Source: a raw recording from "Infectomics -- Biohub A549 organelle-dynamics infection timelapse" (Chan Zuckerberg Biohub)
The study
Live human lung adenocarcinoma cells (A549) carrying fluorescent reporters were filmed in 3D over time on Mantis, a combined label-free and light-sheet microscope. With this marker there are three conditions, each in one well with 81 fields: uninfected control (B2), dengue virus at MOI 5 (B3) and Zika virus at MOI 5 (B4).

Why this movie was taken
It is one field of the dengue well, from a collection imaging cell dynamics with and without infection. It was not chosen for what it shows and may be uneventful. Left: fluorescence, green = CAAX-mScarlet (plasma membrane), magenta = H2B-IFP (nucleus). Right: label-free phase of the same field, one plane. No channel reports which cells are infected. There are 11 frames, 120 min apart, from 5 to 25 h after infection (taking the archive's 'hours post perturbation' as the first frame); 0.260 µm per pixel. Fluorescence is a projection that may not span the full cell depth, reduced in size, with gamma 0.7 and fixed contrast; the brightest parts can saturate. Bleaching, drift and focus were not corrected. Fields of one well can overlap and are not independent replicates.

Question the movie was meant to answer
What, if anything, changes in the shape, membrane, nuclei, number and position of cells in a dengue-exposed well over this period, and how does this compare with uninfected and Zika wells?

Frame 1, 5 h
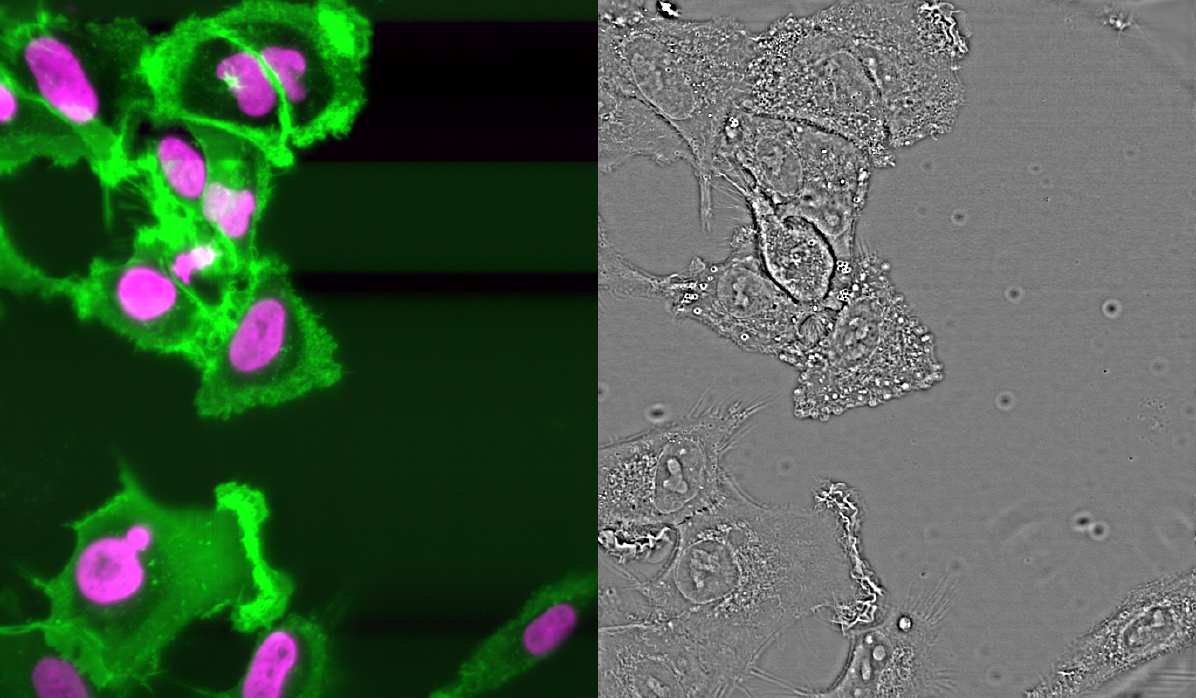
These are A549 lung carcinoma cells, an epithelial line that spreads, crawls and divides while holding loose contacts with its neighbours. CAAX-mScarlet, lipid-anchored mainly at the inner face of the plasma membrane, reports edges, ruffles and folds, while H2B-IFP reports chromatin. Phase adds nucleoli, granules and cell thickness. Dengue is an RNA virus that replicates on remodelled ER membranes in the cytoplasm. At MOI 5 most cells probably met virus, but no channel shows which are infected. In other work one replication cycle takes roughly a day, so 5 h is early, and the film asks whether shape, nuclei or survival change afterwards.

For now most cells are attached and well spread, with smooth nuclei and clear nucleoli. Within the cluster, one thick, rounded cell is probably in mitosis: its chromatin is packed into a jagged bar about 13 by 7 µm, as in prometaphase or metaphase, and no nuclear outline shows around it. The large lower cell has built a thick, ruffled membrane front at the far end of a broad, thin lamella, suggesting it is polarised for migration into open space. The cell at the cluster's lower tip instead has a margin studded with short protrusions or small blebs. The large cell's nuclear bud and the lobed nuclei above are common in aneuploid lines such as this and cannot be credited to dengue.

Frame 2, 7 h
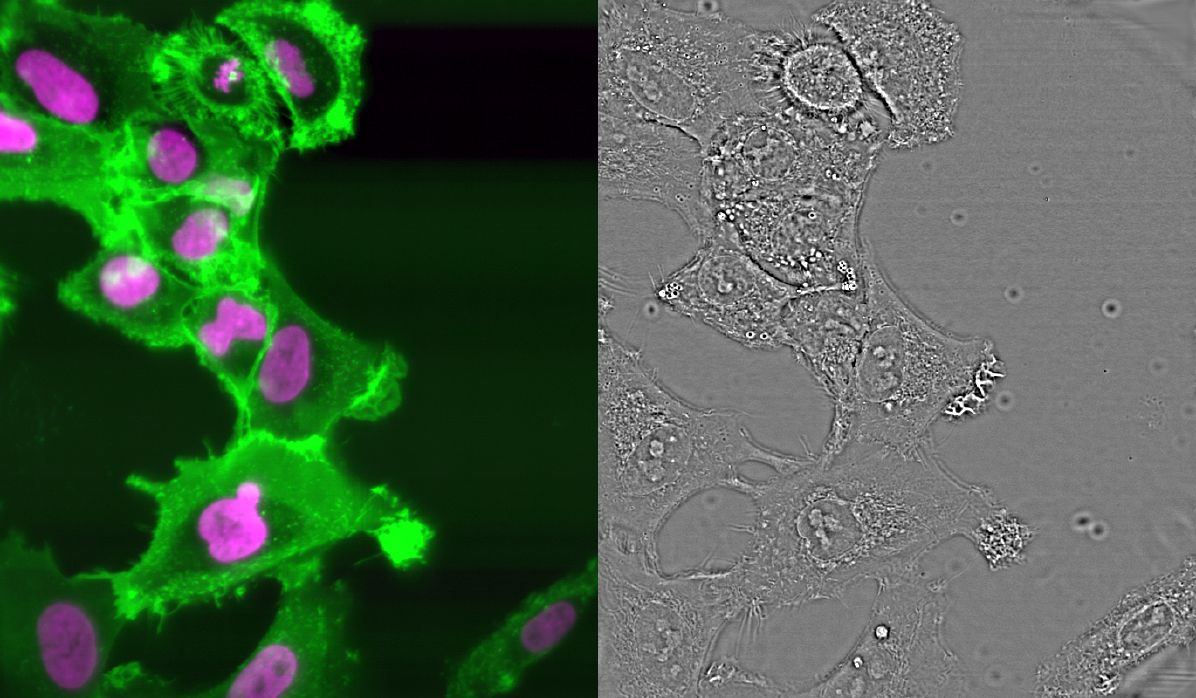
The cells are still dividing and crawling at 7 h, so nothing here yet looks like virus-driven damage. The rounded mitotic cell in the cluster has very likely divided since 5 h: it has flattened, its chromatin bar is gone, and two interphase-like nuclei, one smooth and one lobed, now lie about 25 µm apart on either side of its former place, with CAAX-rich membrane between them. In the top pair, another cell has entered mitosis: it has rounded up, left radial retraction fibres anchored to the substrate, and packed its H2B-marked chromatin into a small, irregular mass, probably prometaphase or metaphase.

The large cell, recognisable by its persistent nuclear bud, has crawled about 34 µm, more than one and a half nuclear widths, in the direction of its earlier ruffle, while the isolated spindle-shaped cell barely moved. Its broad front has shrunk to a dense membrane knot on a narrow process, and it now touches the cluster's tip cell. That cell has replaced its studded margin with a smooth lamella and one localised ruffle, so its earlier protrusions were a transient, reversible state, not early death.

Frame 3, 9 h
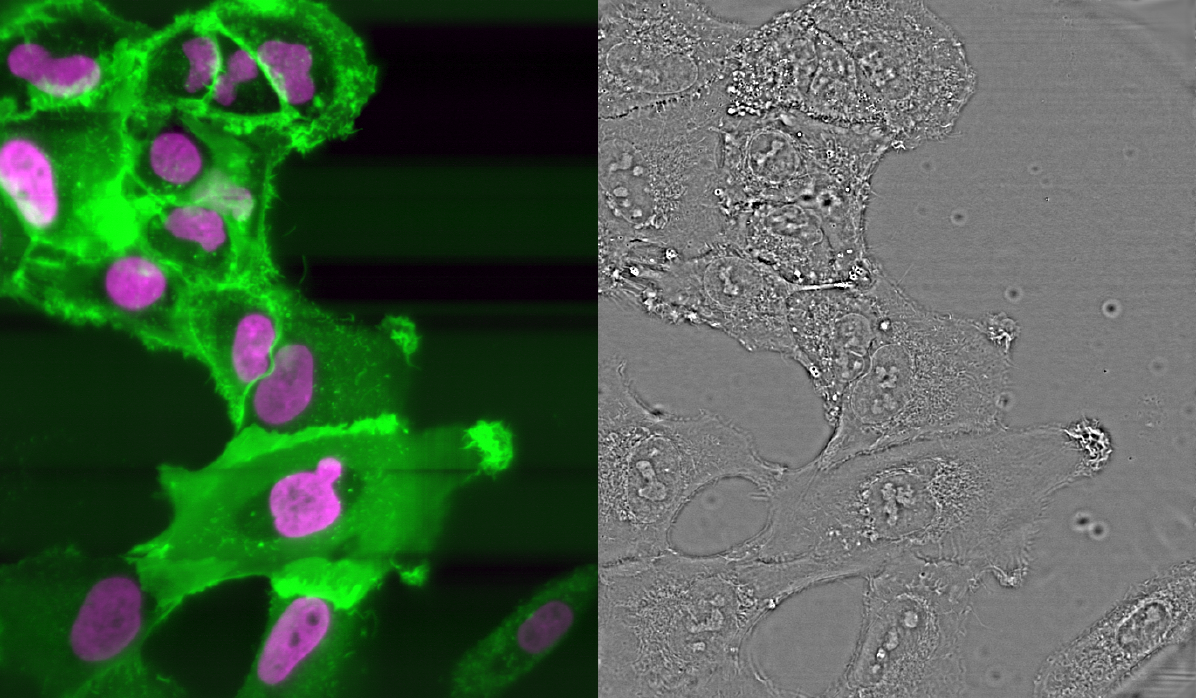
The mitotic cell in the top pair has divided within two hours, so at least this cell can still segregate chromatin and complete a division in the dengue-exposed well. Two nuclei now lie where the condensed chromatin was, with a CAAX-marked boundary between them, and the rounded body and retraction fibres have given way to spread daughters. Their small, irregular nuclei fit recent reassembly after mitosis.

The large cell has advanced by about another nuclear width, carrying its nuclear bud. It has rebuilt a broad lamella behind the membrane knot, so the narrow process at 7 h was a passing phase of protrusion. CAAX-rich bands where it meets the tip cell and the cell below probably mark ruffled or overlapping margins.

Next to the tip cell, the lobed nucleus has become a smooth oval beside a wavy cell boundary. This reversible shape fits post-mitotic rounding or released mechanical strain better than lasting damage. No cell visible here has rounded up to die or detached.

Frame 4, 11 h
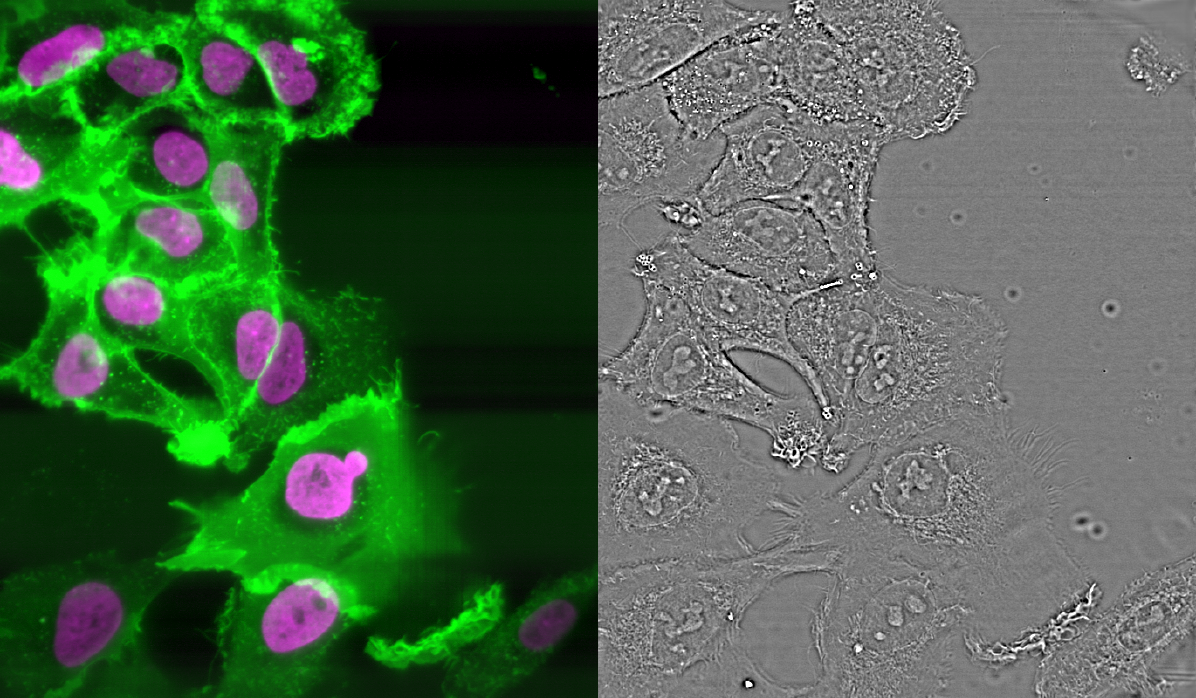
The dengue-exposed cells are still remodelling their fronts and recovering from division. In the top group, the new daughters' nuclei have separated and become larger, smoother ovals, the expected chromatin decondensation and nuclear growth of early G1. The cells remain joined by CAAX-marked boundaries.

The large cell has nearly stopped: its budded nucleus moved only about a third of its width. It has lost the compact membrane knot, and phase shows a wide, thin lamella fringed with fine fibres, probably retraction fibres left as the front reorganised. A long new ruffle lies near the spindle cell, but its owner is unclear.

Below the cluster, a spread cell now occupies space that was open at 9 h and ends in a dense CAAX-rich ruffle beside the tip cell. It probably crawled in from outside the field; a division between frames is less likely given its full-sized nucleus. Nucleoli remain clear, and no cell has visibly died.

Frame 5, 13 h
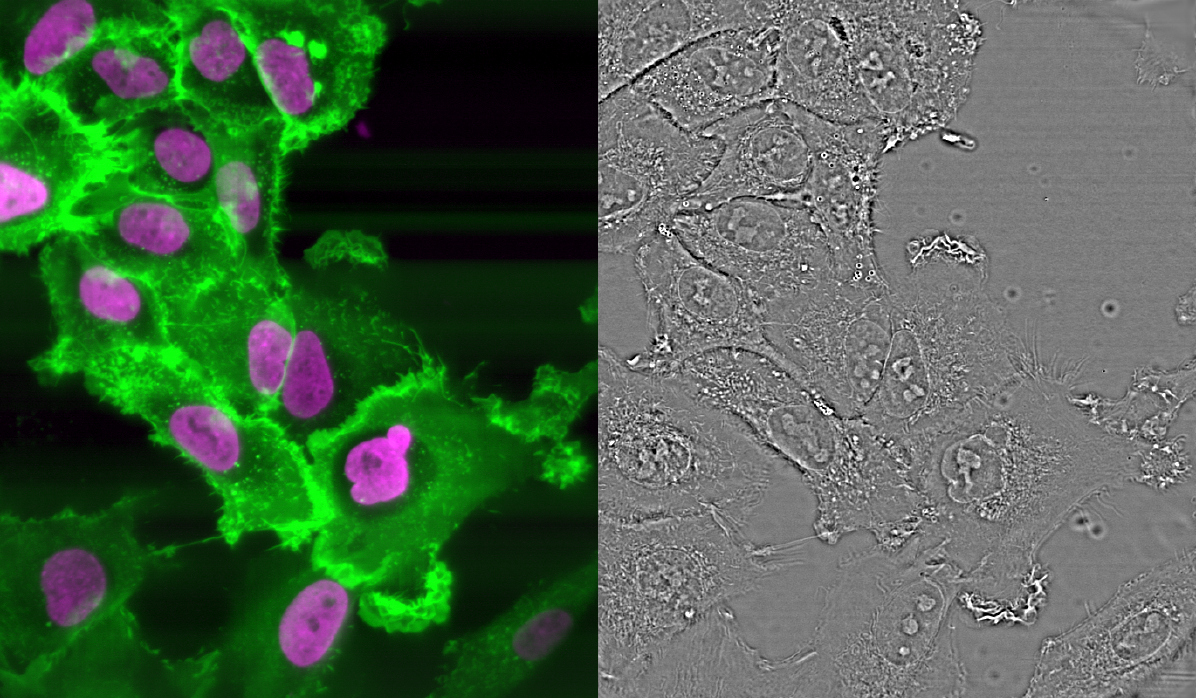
The cells are moving and closing gaps, still with no loss to infection in view: the same 16 or so H2B-marked nuclei can be followed, with no mitosis or rounding up. The cell owning the dense CAAX ruffle at the cluster's base has moved its nucleus about two nuclear lengths along its process to where that ruffle lay. The slit beside it has closed and its front now abuts the large cell, as if an anchored front pulled the body forward.

The large cell has resumed crawling, by about one nuclear width. Its lamella now ends near two dense ruffles, probably its own, and its nucleus is newly indented while keeping the bud, perhaps from mechanical strain. The tip cell appears to have sent a thin lamella sideways, capped by a crescent ruffle.

Phase also shows a spread, nucleolus-bearing cell below the cluster with almost no H2B signal, so fluorescence alone undercounts cells.

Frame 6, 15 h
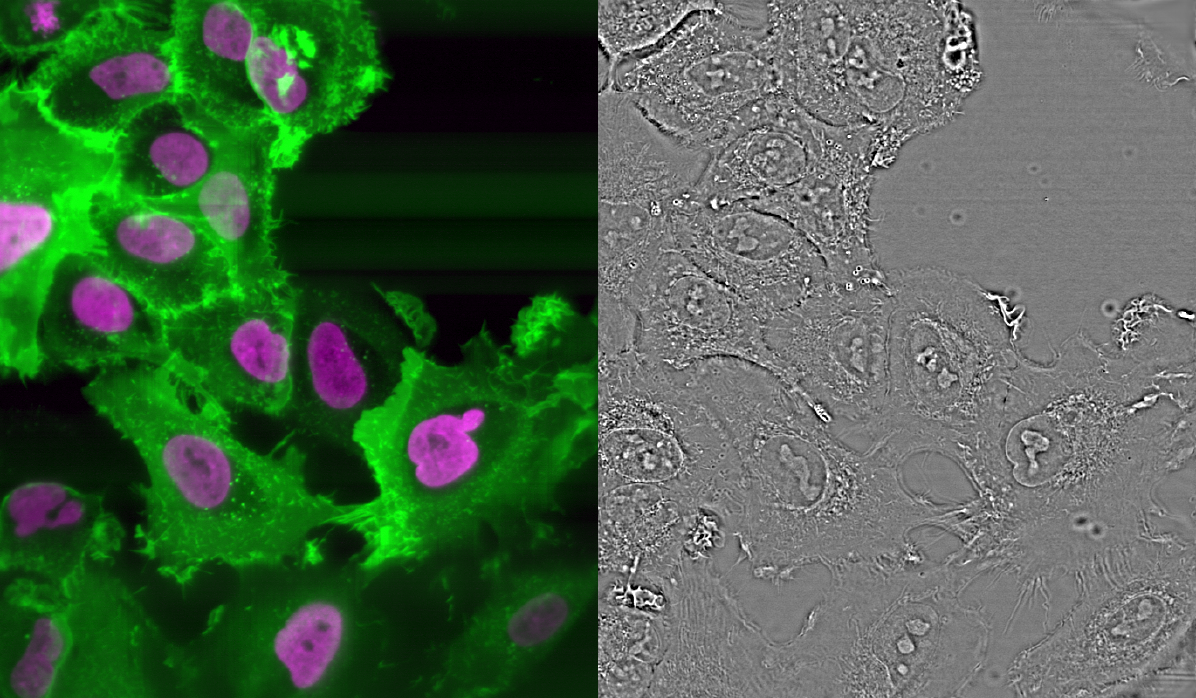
The dengue-exposed cells are still cycling at 15 h. Below the cluster, one smooth nucleus has been replaced by two, a lobed one and an elongated one, on either side of its former position. Each carries roughly half the H2B signal of the nucleus they replace, and re-spreading, ruffled membrane lies near them, so the cell very likely divided between frames. The lobed shape of one daughter may mean imperfect nuclear reassembly or segregation. At the upper edge, a nucleus has given way to small, bright, irregular chromatin in a thicker cell. It is probably mitotic, but the cell is cut off and early death cannot be excluded.

The cell at the cluster's base has flattened, exchanging dense CAAX-rich folds for a thin, broad lamella. The large cell has crawled about a nuclear width away, so their broad contact is now a fan of strained tethers beside open gaps. It has lost its lower crescent ruffle and probably built another near the opposite margin.

In the top group, a CAAX-rich patch over one nucleus has grown, perhaps folded or internalised membrane; it is not specific to dengue.

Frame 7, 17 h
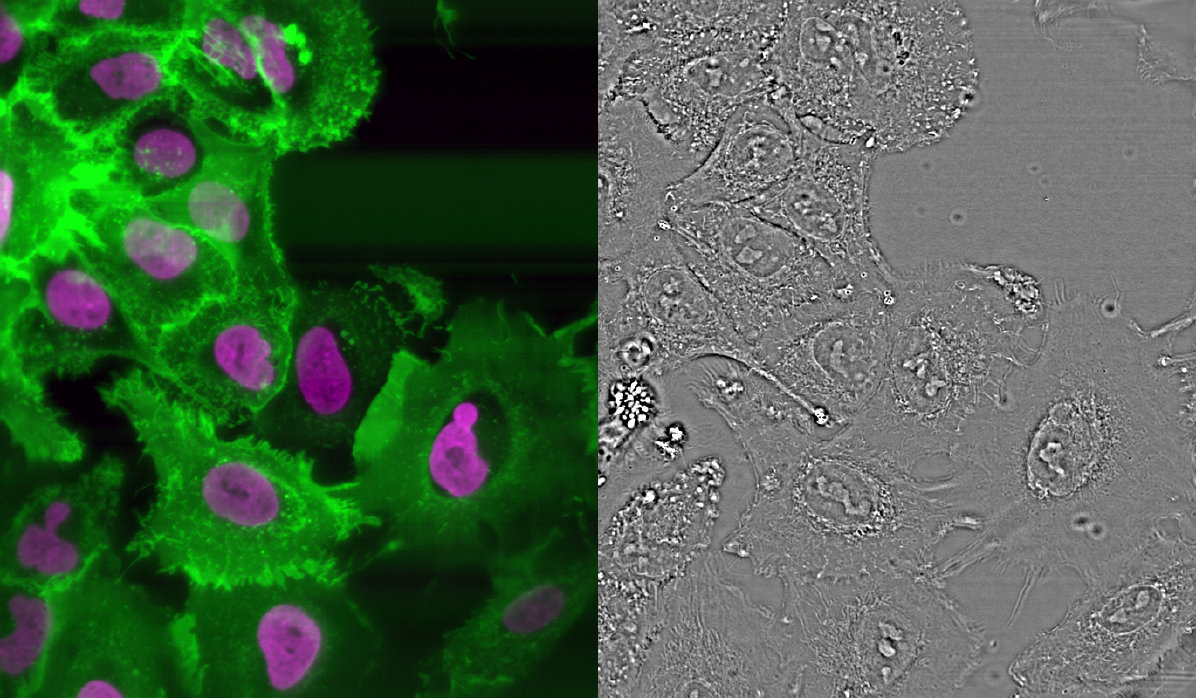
The well now shows its first likely cell death, alongside continued cycling. Below the cluster, the H2B-poor cell with clear nucleoli is no longer recognisable, and phase shows a mulberry-like mass of refractile beads with smaller bodies close by. This looks like apoptotic blebbing and fragmentation. Debris that drifted in is possible, and with so little H2B, chromatin condensation cannot be checked. Apoptosis has been implicated in dengue cytopathology in other work (PMC2045667), but a single death could equally be background.

At the upper edge, two smooth nuclei now flank the site of the bright, irregular chromatin, favouring completed mitosis over death there. The lobed nucleus below the cluster has instead gained a necked bud.

The base cell has reversed its flattening, drawing in its lamella and studding its margin with short CAAX-rich protrusions as its nucleus shifted toward the large cell. The large cell has barely advanced; it has lost its ruffles and spread thin, while its nucleus narrowed and its bud became more distinct. The top group's CAAX patch has shrunk to a few bodies beside the nucleus. They lie over small dark vacuoles in phase, so they are probably internalised membrane rather than a surface fold.

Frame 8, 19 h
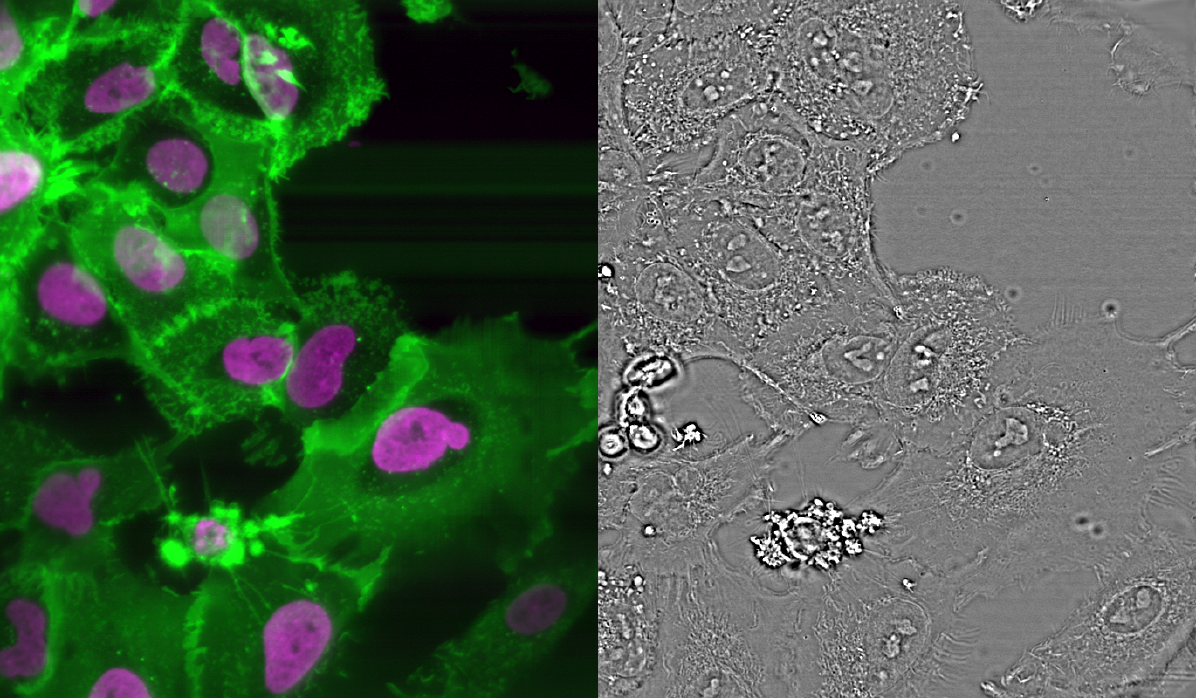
The well now shows a clear cell death, in a cell that can be followed. The base cell, spread with a smooth nucleus and clear nucleoli at 17 h, has collapsed into a knot of CAAX-rich blebs around a shrunken, mottled H2B remnant, trailing fine fibres still attached to the substrate. This fits apoptosis: actomyosin contraction probably drove the blebbing as adhesions released and chromatin condensed. Its drawn-in, studded margin at 17 h may have been the start, although the tip cell recovered from a similar state. Two deaths in about four hours would fit dengue-induced killing, but without an infection marker or the control well that stays a guess.

The earlier mulberry-like mass has given way to a few smooth, rounded bodies, perhaps swollen apoptotic remnants. Surviving neighbours keep moving: the large cell has shifted its nucleus toward the vacated space, and that nucleus has rotated and widened again, so its narrowing was reversible. The lobed-nucleus cell has also flattened.

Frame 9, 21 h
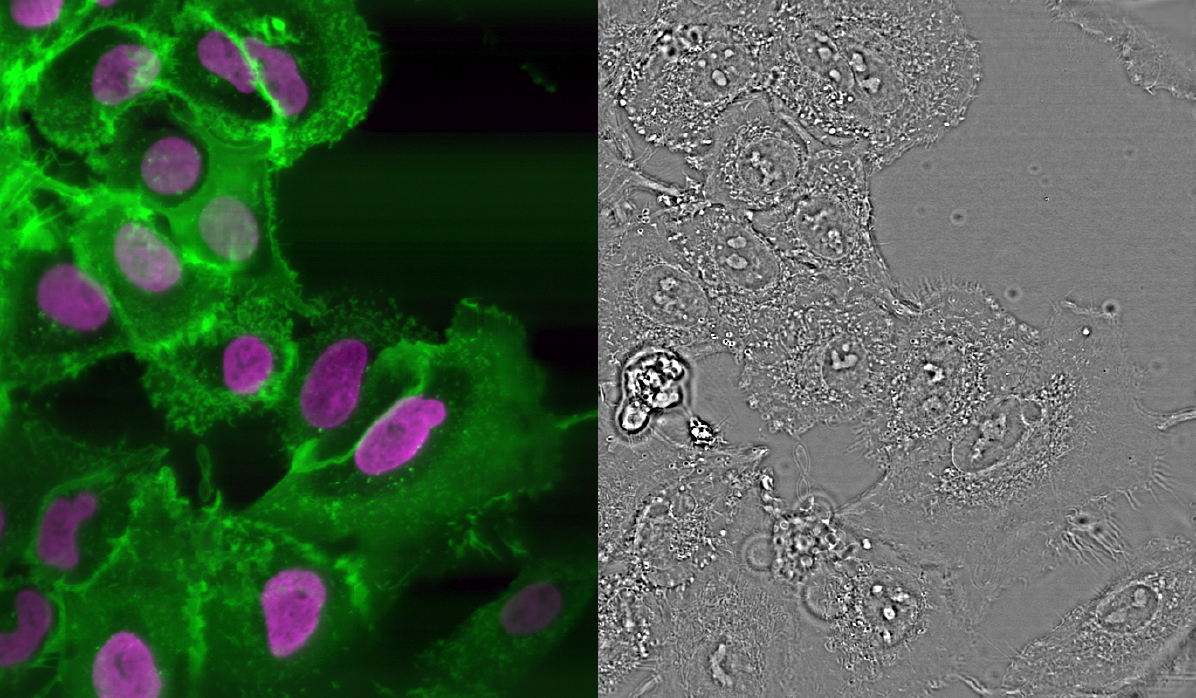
The dead base cell is breaking down while its neighbours fill the space. Its CAAX-rich blebs and H2B remnant have vanished from fluorescence, yet phase still shows a granular, less refractile mass ringed by pale blisters. This fits secondary necrosis, in which an uncleared apoptotic cell swells, ruptures and leaks its contents; the remains could instead have lifted out of the fluorescence depth. Ruffled CAAX membrane now spreads across the site, and the nearest nucleus below has shifted toward it, so survivors probably reclaim the substrate.

The large cell has spread a lamella toward open space away from the corpse, leaving fine retraction fibres on the opposite side. Its nucleus has narrowed again, with the bud blunted. In the cluster, the lobed nucleus beside the tip cell has become a small, rounded oval as the two nuclei separated. Its clear nucleolus argues against chromatin collapse.

At the cluster's outer edge, one nucleus is lost from view among CAAX-rich strands; exit from the field is as likely as death.

